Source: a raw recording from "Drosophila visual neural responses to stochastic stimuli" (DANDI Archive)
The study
The authors image neurons of the motion-detection circuit in the optic lobe of living fruit flies by two-photon microscopy during visual stimulation. They alter ion channel expression in single cell types to ask how the timing of inputs to the direction-selective T4 and T5 cells sets the speed tuning of motion detection.

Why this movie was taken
It is one of many recordings and was not chosen for what it shows; it may be uneventful. It is from a female control fly (Mi1_ArcLD, no manipulation listed); other files show flies expressing the sodium channel NaChBac in Mi1. Mi1 neurons, excitatory medulla inputs to T4, carry the voltage indicator ArcLight, which dims slightly on depolarisation. One greyscale fluorescence panel, excitation 930 nm. The clip covers 0 to 59.69 s in 195 frames, each averaging 4 raw frames (about 0.31 s per frame at the stated 13 Hz; a header says 3 Hz, taken as an error). Averaging, 1 px smoothing and fixed contrast may hide voltage signals. The stimulus shown during the clip is not stored; stripes or uniform flicker are probably stray stimulus light. Frames appear already motion-corrected, which can leave black margins and jumps; bleaching is uncorrected. Scale not recorded; orientation may be rotated or mirrored.

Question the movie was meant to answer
How does the membrane voltage of Mi1 neurons in a control fly behave over time during a visual stimulation session?

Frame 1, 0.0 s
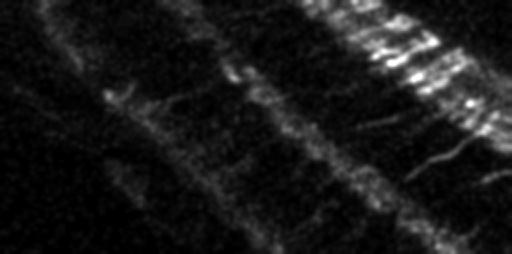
The Mi1 neurons shown here carry the ON pathway through the fly's medulla, with one Mi1 cell per retinotopic column. In other work, L1 hyperpolarises when light increases and inhibits Mi1, so its silence releases Mi1 (PMC6079023); but Mi1 keeps its ON response without its own glutamate-gated chloride channel, so GABA inputs share the task (PMC6845231). Mi1 then depolarises and excites T4 dendrites in the deepest medulla layer. Mi1 is thought to signal mainly by graded voltage, so the speed and shape of its response help set T4's speed tuning. This control fly gives the natural time course against which NaChBac-expressing Mi1 cells can be compared.

The Mi1 population is cut across its stratified arbors: three roughly parallel bands, probably layers M1, M5 and M9–10, with the middle one M5. In the brightest band, paired, elongated processes repeat side by side, as expected of neighbouring columns, and thin neurites leave it toward the middle band, as connecting axons would. Beyond the dimmest band lies a faint patch that could be cell bodies; medulla cell bodies sit outside the layers (PMC5991427), so this would make that band distal M1, but one frame is too noisy to tell.

No voltage state can be read yet. ArcLight dims on depolarisation, but absolute brightness also depends on expression, membrane density and depth, so the strong band need not be hyperpolarised.

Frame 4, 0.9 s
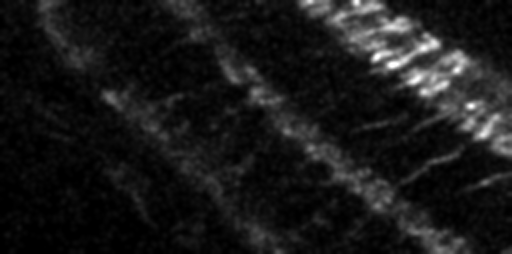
All three Mi1 arbor layers dim slightly together over this first second. From the first two averages to 0.9 s the signal falls by about 4% in the brightest layer, about 4% in the dimmest and 1% in the middle one. That is the direction ArcLight takes on depolarisation, and a few percent is the size expected of a graded response, so a shared depolarisation is possible. A single small fall with no stimulus record could equally come from a change in depth or in excitation.

Depth certainly changes. One thin axon joining the bright band becomes visible by 0.6 s and is clearer by 0.9 s, while its neighbour loses its visible link to the arbor. Over the same time a round swelling in the brightest layer loses nearly a fifth of its signal, far more than its neighbours. Voltage should not reveal one length of axon and hide another, and growth would be far too slow, so the living brain has probably shifted slightly in depth, perhaps through muscle activity or haemolymph pulsation.

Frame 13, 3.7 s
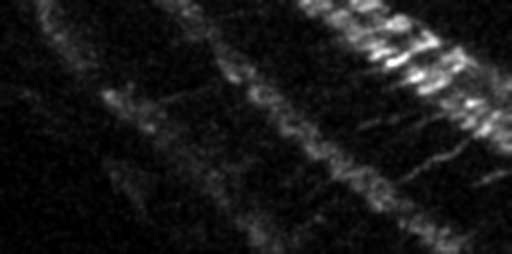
After the first second the Mi1 population shows no further shared voltage change: each arbor layer stays within a few percent of its mean, as much as it flickers from one average to the next. Each Mi1 samples its own point in visual space, so a spatially varied stimulus could depolarise some columns while hyperpolarising others, leaving the population nearly level. Each average lasts 0.3 s, so faster graded responses to brief flashes would also be blunted.

The long axon's link to its arbor returns only in part, waxing and waning: it is weak at 1.5 s, fairly clear at 2.5 s and weak again at 3.4 s. The neighbouring axon weakens around 1.8 s, recovers by 2.8–3.1 s, then fades by 3.7 s, just as a round swelling in the brightest layer strengthens. This reversibility supports slight back-and-forth brain movement rather than growth or retraction. A faint neurite spans much of the gap between the middle and dimmest bands, consistent with columnar axons continuing beyond M5, but its flicker is no larger than noise.

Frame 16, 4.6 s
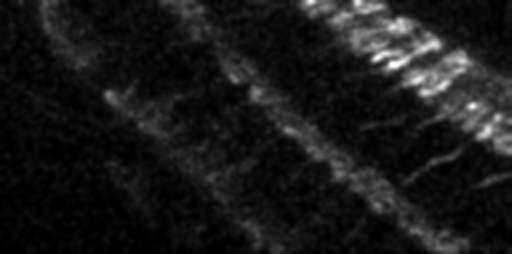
The Mi1 cells show no sustained, shared voltage swing. One swollen process in a column of the brightest arbor layer holds its signal to 4.3 s and is about a tenth dimmer at 4.6 s, the direction ArcLight would take on depolarisation, but the process beside it does not dim. If both belong to one Mi1 cell, graded voltage should spread through such a short arbor and dim them together, so a slight change in depth is the likelier cause. A true response confined to one cell can't be excluded from a single frame.

The stronger axons fit this reading: the short axon leaving the bright layer becomes more distinct at 4.6 s while the separate segment beside it weakens. The faint neurite between the middle and dimmest bands is hard to follow here, but it is close to the noise, so it says nothing about movement.

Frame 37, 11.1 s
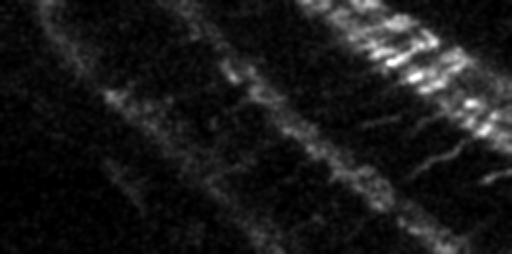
The Mi1 population holds its overall brightness through these six seconds, with every layer near its mean and no lasting dimming that would report sustained depolarisation. In the brightest arbor layer, the process that dimmed at 4.6 s is strong again by 8.0 s, weaker around 8.9–9.8 s and strong at 11.1 s, while the process beside it does not follow. A round swelling in a neighbouring column is also at its strongest at 11.1 s. Such reversible, unequal changes weaken a voltage explanation if the two processes belong to one Mi1 cell, though brief graded responses could still be hidden by averaging.

Taken together, the frames so far resolve the faint patch beyond the dimmest band: a rounded body with a dark centre, like a cell body around an unlabelled nucleus, with another smaller one nearby and thin fibres running between them and the layer. Mi1 cell bodies lie in the medulla cortex, outside the layers (PMC5991427), so the dimmest layer is probably distal M1, which receives L1 input, and the brightest one M9–10, which contacts T4. The columnar axons also converge toward the brightest layer, as they should toward the inner face of a curved medulla.

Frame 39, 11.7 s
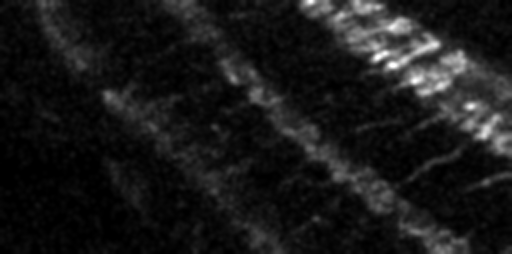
The Mi1 cells show no shared voltage swing in this half second; what changes is which parts of each cell lie in the optical section. The round swelling that was strong at 11.1 s loses nearly a fifth of its signal by 11.4 s and stays lower at 11.7 s. At the same time a short axon stub emerges from the base of one column and the axon next to the long one becomes distinct at 11.4 s, while the long axon loses signal where it meets its arbor at 11.7 s. Growth or retraction would be too slow for this.

The arbors agree: the swollen process beside the new stub becomes less distinct as the membrane around it fills in, so signal rises and falls within a very small part of what is probably one cell. Graded voltage should be nearly uniform over such a short distance, so slight tissue movement fits better than depolarisation. The dimmest layer brightens by about 3% as the brightest one falls by about 2%, which a depolarisation shared along each cell would not do.

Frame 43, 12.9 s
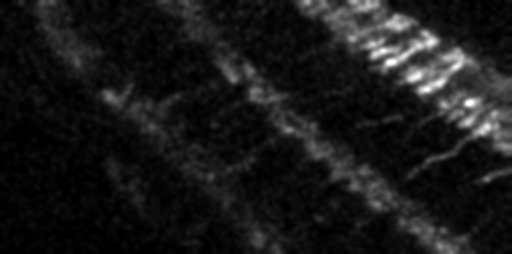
The Mi1 cells show no shared voltage swing; instead the optical section moves to a new depth in the arbors, mostly between 12.6 and 12.9 s. In the column with the short axon stub, separate swellings begin to join at 12.6 s and become one hooked process crossing the layer by 12.9 s, while the stub fades. Depolarisation would dim ArcLight along this process, not fill in its gaps, and outgrowth would take far longer. The varicose process was probably already there, entering and leaving the section.

The long axon farther along regains its link to the arbor, intermittently from 12.0 s and most clearly at 12.9 s. At the same time, short forked neurites sharpen along the dimmest band, and a faint one reaches from it toward the middle band. Such simultaneous changes across layers fit whole-tissue movement, but small, brief voltage responses could still lie beneath it.

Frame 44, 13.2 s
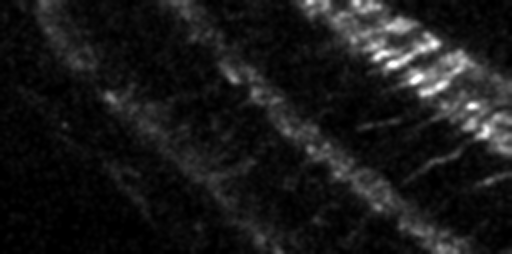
The Mi1 cells show no shared voltage swing here; the optical section keeps shifting through their arbors. In the column whose process looked hooked at 12.9 s, the outer bend, farthest from the axons, loses signal while the inner end stays strong, and the swelling beside it brightens slightly as a faint axon stub reappears at its base. Depolarisation could dim the bend, but voltage should spread almost evenly over so short a process, so part of it has probably left the section.

The axons again change in opposite directions: the one next to this column now runs unbroken into its arbor, while the long axon's link weakens. Along the dimmest band the short fork weakens too. The thin strand beyond that band runs nearly parallel to the layer, unlike the columnar axons that cross between layers. It leaves the rounded, dark-centred body there, so it is more likely part of a labelled cell body and its fibre, which fits the dimmest layer being distal M1.

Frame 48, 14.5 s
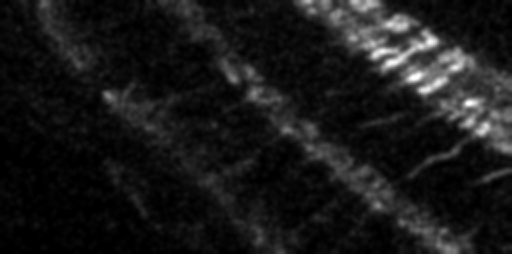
The Mi1 cells again show no shared voltage swing; the most useful new evidence is about their wiring. By 14.5 s a faint neurite rising from the dimmest band can be followed almost to the middle band, and another leaves the dimmest band near its forked neurites in the same direction. This strengthens the reading that columnar Mi1 axons run on past the middle layer, so all three bands probably belong to the same cells.

In the brightest layer, the axon stub that reappeared at 13.2 s is clearest at 13.5–13.8 s and then fades, while the process beside it breaks at its outer bend, rejoins at 13.8 s and partly separates again by 14.5 s. The long axon loses its arbor link at 13.5 s and regains it by 14.5 s. Voltage would not break and restore such short lengths of membrane, so slight depth movement still fits best, and averaging could still hide small, fast responses.

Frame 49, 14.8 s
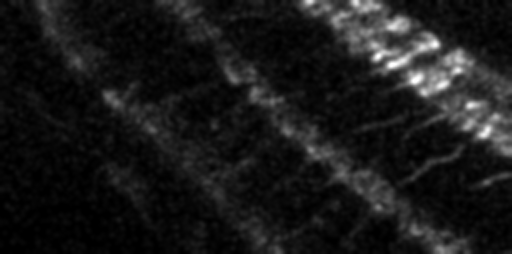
The Mi1 cells show no shared voltage swing in this third of a second; the optical section moves again, and this time it catches more of the axons. The axon that was only a faint trace at 14.5 s now runs clearly into its arbor in the brightest layer, and a short stub sharpens at the base of the neighbouring column, while the long axon loses its arbor link once more. In that column, one elongated process separates into two swellings as the membrane between it and its partner fills in. Depolarisation should dim such a short process almost evenly, so a change in depth remains the likelier cause.

Faint neurites also appear on both sides of the middle band, one reaching toward the brightest layer and another toward the dimmest. They fit columnar Mi1 axons passing through M5, although none can be followed through all three layers in this frame. Any small, fast voltage response remains unresolved.

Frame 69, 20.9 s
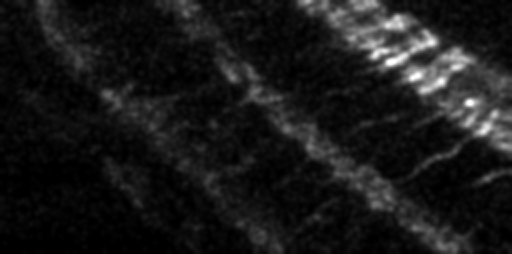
The Mi1 population holds its voltage signal steady across these six seconds: all three arbor layers average within half a percent of their means, so there is no sign of sustained, shared depolarisation. Faster graded responses to the stimulus could still average out.

Individual processes keep sampling different depths. In the brightest layer, one elongated process separates into swellings by 16.9 s and is nearly continuous again by 20.0–20.9 s, while a swelling in the next column alternates between round and elongated and is about a fifth stronger than average at 20.9 s. The axon that ran clearly into its arbor at 14.8 s fades unevenly and is faint by 20.9 s, when its neighbour's link to the arbor is clear. Such back-and-forth, opposite changes again favour slight brain movement.

At 17.8 s faint strands run along the outer face of the brightest layer, away from the axons. No cell body can be made out on that side, whereas dark-centred bodies lie beyond the dimmest layer, so the strands are more likely arbor lying out of focus, and the brightest layer is probably proximal M9–10.

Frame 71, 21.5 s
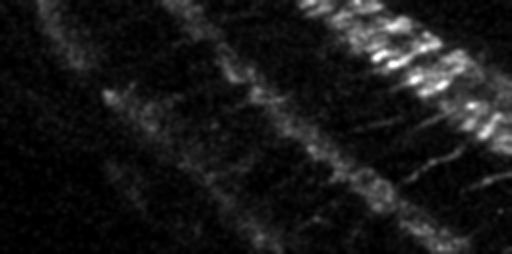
The Mi1 cells show no sustained, shared voltage swing; the optical section shifts again, swapping which stretches of axon it catches. The long axon still meets its arbor in the brightest layer at 21.2 s but weakens at that link by 21.5 s, while the neighbouring axon, faint at 21.2 s, runs clearly into its own arbor. Where the long axon joined, separate swellings merge into one rod-like process, and a round swelling in the next column loses about a fifth of its signal from 20.9 to 21.5 s. Depolarisation would dim ArcLight, and hyperpolarisation might brighten the whole process, but neither would fill its gap while the adjoining axon weakens.

A short stub also emerges at the base of another column from 21.2 s, probably the start of its axon. The middle and dimmest layers do not follow the brightest one, which falls by about 2%. Such opposite or unmatched changes again fit slight brain movement, which would mask the few-percent graded responses expected of Mi1.

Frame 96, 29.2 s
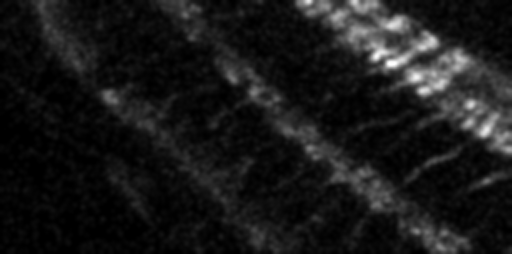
All three Mi1 arbor layers run slightly low together for part of these eight seconds. From about 24 to 27.5 s each averages 1–1.6% below its mean, then mostly recovers by 29 s. ArcLight dims on depolarisation, so a small shared depolarisation is possible, and its appearance in every layer is what a voltage change spreading through whole Mi1 cells would give. The dip is barely beyond what independent flicker produces, though, and depth also shifts, so it can't be called a response. A shared change of 3% lasting 3 s would have stood out clearly.

The brightest layer shows the shift. A round swelling is about a fifth below its mean at 25.2 s and back near it by 29.2 s, while a short axon stub in another column is stronger than usual. The long axon's link is fair at 22.8–24.0 s and weak by 28.0 s, when a separate axon segment has also faded. Such unequal changes favour depth over depolarisation within single arbors. By 29.2 s a neurite leaves the middle band toward the dimmest one, as columnar Mi1 axons passing M5 should, but it is too close to the noise to time its appearance.

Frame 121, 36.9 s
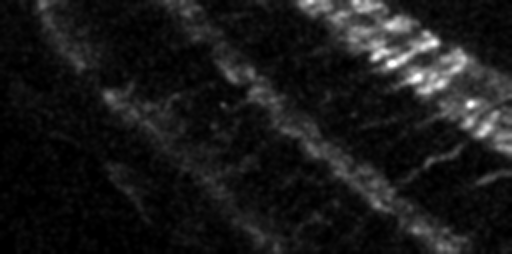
The Mi1 population shows no sustained, shared voltage swing. The middle and dimmest layers stay within about 1% of their means on average, while the brightest layer runs about 1% low to 32 s and is about 2% above its mean at 36.9 s, so it shows no fading that bleaching would explain. A rise in one layer alone does not fit hyperpolarisation of whole Mi1 cells. Opposing responses in different columns, or brief ones, could still be averaged away.

The section's depth accounts for that rise. In one column of the brightest layer, neighbouring swellings link into a nearly continuous process by 34.5 s and are separate again by 36.9 s, while a round swelling in another column gains about a quarter of its signal. The neighbouring axon runs clearly into its arbor at 30.5 and 33.2 s, then weakens as the long axon stays distinct.

A faint neurite leaves a new stretch of the middle band toward the dimmest one at 30.5 s and again at 34.5–35.7 s, so another columnar axon probably continues past M5. At 36.9 s a thin fibre touches the brightest layer's outer face. With dark-centred bodies visible only beyond the dimmest layer, it is unlikely to be an Mi1 cell-body fibre.

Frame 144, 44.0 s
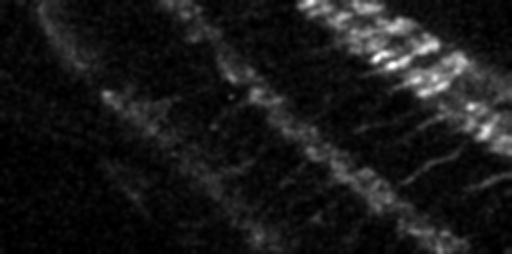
The brightest Mi1 arbor layer changes most here: it peaks about 5% above its mean at 37.2 s and falls to about 4% below it by 44.0 s. ArcLight would dim that way on depolarisation, but the middle and dimmest layers hold within about 1–2% at those times. Voltage should spread through each Mi1 cell to every layer, so a local change in what the section catches is likelier than shared depolarisation.

The arbors say the same. At 37.2 s a round swelling is about a quarter above its mean and a short axon stub is weak; by 38.2 s both are reversed. Later, one swelling near that stub is about a quarter weaker by 44.0 s than at 36.9 s, while the two beside it have merged into one process by 42.8 s and stay joined. If these belong to one Mi1 cell, voltage should affect them alike, so a small change in depth fits better. The neighbouring axon, weak at 37.2 s, is clear again at 38.2 and 44.0 s.

A neurite from the middle band toward the dimmest shows at 38.2 s and from 41.5 s, again supporting axons that pass through M5. Fine strands at the brightest layer's outer face at 39.4 s can't be traced to any cell body, unlike the fibres beyond the dimmest, probably distal, layer.

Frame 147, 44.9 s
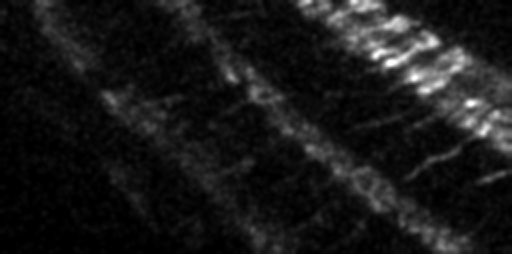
The Mi1 cells show no shared voltage swing in this second; the section moves slightly again and catches different lengths of their axons. In the brightest layer, the short stub and the axon of the next column are clearest at 44.3 s and weaker by 44.9 s. Over the same time the separate axon segment can be followed farther toward its arbor, and the long axon, whose link is lost at 44.6 s, runs right up to a swelling by 44.9 s.

Swellings near the stub and in the column beside the long axon brighten by 44.9 s. Hyperpolarisation would brighten ArcLight, but here it coincides with axons appearing and disappearing, so depth is the likelier cause.

By 44.9 s the M5 arbors include ring-like outlines with dim centres. These could be membrane-bound ArcLight around a process cut across, or fine branches around unlabelled neurites; the resolution cannot separate them.

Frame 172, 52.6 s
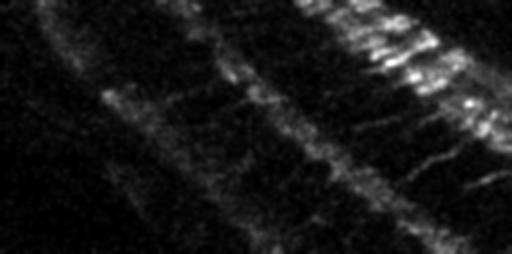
The Mi1 population again holds its voltage signal without a sustained, shared swing for nearly eight seconds: each layer averages within 1% of its mean. If Mi1 is following the stimulus, its graded responses remain too small, too brief or too varied between columns to appear here.

Local changes still follow depth. In the brightest layer, a stub and the next column's axon both run into their arbors at 46.2 s and most clearly at 50.2 s. Both weaken at 48.6 s, when the long axon's link is stronger and a round swelling is about a quarter above its mean; by 52.6 s that link is less distinct. Paired swellings above the stub's neighbour join at 47.4 s and separate by 50.2 s, which voltage would not do.

A faint neurite from the dimmest band nearly reaches M5 at 52.6 s, consistent with Mi1 axons crossing both gaps. The ring-like M5 outline noted at 44.9 s is hard to see in this single frame, but it persists when frames are averaged, so it is stable Mi1 structure: branches around dark spaces, perhaps occupied by unlabelled neurites.

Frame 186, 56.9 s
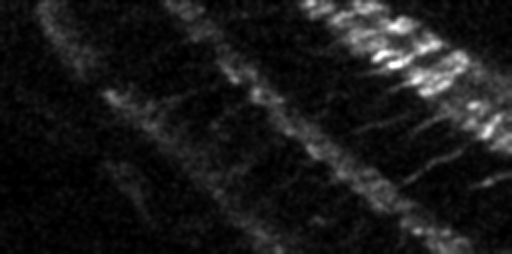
The Mi1 population still shows no sustained, shared voltage swing, and here the brain leaves its usual depth and then returns to it, in the clearest such excursion so far. At 53.2 s a short axon stub and the next column's axon both run into their arbors in the brightest layer. From about 53.8 to 55.4 s both links weaken, the long axon joins its arbor strongly, one elongated process becomes nearly continuous, and a round swelling rises to almost half above its mean. The brightest layer rises by about 2–3% while the middle and dimmest layers do not, so this is not a voltage change shared along Mi1 cells. By 56.3 s the earlier arrangement is back: the stub and axon return, and that process again looks like a loop.

This gives a fairer voltage comparison, because 53.2 and 56.3 s sample nearly the same depth. The brightest layer differs by less than 1% between them, so any lasting change in Mi1 voltage was small; brief graded responses could still be missed.

By 56.9 s the round swelling has dimmed while the elongated process nearby remains bright. Depolarisation of one cell is possible, but depth is likelier.

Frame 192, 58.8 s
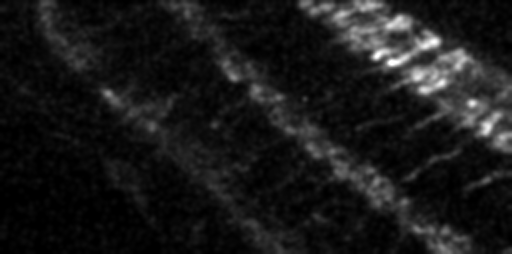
The Mi1 population ends the clip without a sustained, shared voltage swing: in these last seconds the middle layer runs about 1–2% above its mean and the brightest about 2% below, opposite directions that voltage spreading through whole cells would not give. The round swelling that had dimmed at 56.9 s recovers by 57.5 s, holds to about 58.2 s, then weakens again through 58.8 s, while the elongated process nearby stays strong. A brief or small depolarisation of this cell, or small depth movements, could produce such flicker.

Depth explains the axons better: the long axon's link to its arbor grows weak and stays short of it by 58.8 s, while the next column's axon persists and strengthens. The faint neurite from the dimmest band toward M5 also fades over these frames. These changes last longer than the earlier reversals, so the brain seems to be settling at a slightly different depth.

Over the minute, this control Mi1 population probably held a stable mean voltage. Its stimulus-locked graded responses cannot be judged without the stimulus timing and the faster, unaveraged signal.

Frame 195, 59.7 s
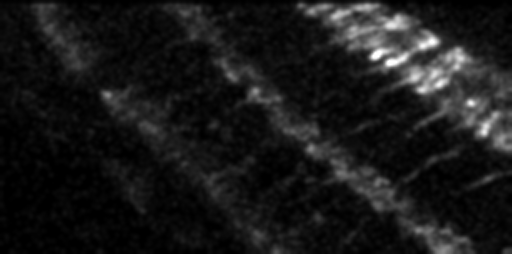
The Mi1 population shows no shared voltage swing in this last second, and the three arbor layers keep their relative brightness. The round swelling in the brightest layer remains a little below its mean at 59.4–59.7 s, no more than its earlier flicker, and with depth shifting this can't be read as depolarisation.

The section still moves slightly through the cells. The short axon stub can be followed farther from its arbor at 59.4–59.7 s, while the next column's axon is strong and the long axon stops short of its arbor, its link about a third weaker than average. Along the dimmest, probably distal, band, the branch seen at 58.8 s fades as another neurite, farther along, becomes clear toward M5 by 59.4 s. A short neurite also leaves M5 toward that band. Both fit columnar Mi1 axons crossing this gap, though neither can be followed all the way across.

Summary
Mi1 neurons carry ON signals through the medulla, one per column. In other work, they depolarise to light increments, through graded voltage, and excite T4. Here, ArcLight shows three arbor layers, probably M1, M5 and M9–10. Averaged over the minute, rounded bodies with dark centres, and fibres like cell-body fibres, lie beyond the dimmest layer and not beyond the brightest. Medulla cell bodies sit in the cortex outside the layers (PMC5991427), so the dimmest layer is probably distal M1 and the brightest M9–10; the axons also converge toward the brightest. Neurites cross both gaps.

No layer changed by as much as 1% from start to end, so bleaching was slight and there was no lasting, shared dimming that would report depolarisation. Local change was mostly reversible. For about an eighth of the clip, in brief excursions (0.0, 12.9, 14.5, 20.9, 37.2, 48.6 and 54.2 s), the same view returns: a round swelling is about 30% brighter, the long axon is better joined to its arbor, and a short axon stub and the next axon are weaker. The brightest layer is then about 3% brighter, while the other two do not change on average. Slight brain movement in depth explains this better than voltage or growth.

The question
The movie answers only partly. It argues against a large, lasting, population-wide voltage shift in these control Mi1 neurons. Each layer varied by about 2% between 0.3 s averages, and a shared 3% change lasting 3 s would have stood out. Two smaller shared dimmings remain as candidates for depolarisation: a fall of 3–4% after the first 0.3 s, and a dip of 1–1.6% at about 24–27.5 s. Both are weak, and depth or excitation could cause them.

It does not show how Mi1 voltage follows the stimulus. Candidate local dimming, at 4.6 and 56.9 s, was brief, confined to single processes, and matched by axons entering and leaving the section. Graded responses of a few percent, or opposite responses in different columns, would be lost in 0.3 s averages. Stimulus timing and unaveraged traces from single columns are needed.

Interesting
1. The arbors leave a usual view for a second or less and return, at irregular times (0.0, 12.9, 14.5, 20.9, 37.2, 48.6, 54.2 s). The brain may be moving between depths, driven by muscle or haemolymph. I am fairly confident of movement, but not of its cause. Fast volume imaging with a voltage-insensitive red membrane marker, while tracking proboscis and leg movement, would test this.

2. Neighbouring columns of the brightest layer differ persistently: one stretch stays dim beside strong arbors, and a dark cleft separates two columns (0.0 to 59.7 s). Uneven expression, cells lying outside the section or different resting voltage could explain it. I am confident of the pattern but unsure of the cause. A volume stack with a second membrane marker would help, as would patch recordings from Mi1 cells.

3. Two dark-centred bodies and several thin fibres persist beyond the dimmest layer in averages from every third of the clip. They are probably Mi1 cell bodies and their fibres, though off-target cells are possible. I am fairly confident they are cell bodies, less so of their type. Sparse labelling with neuropil and nuclear stains would identify them and confirm which side is distal.

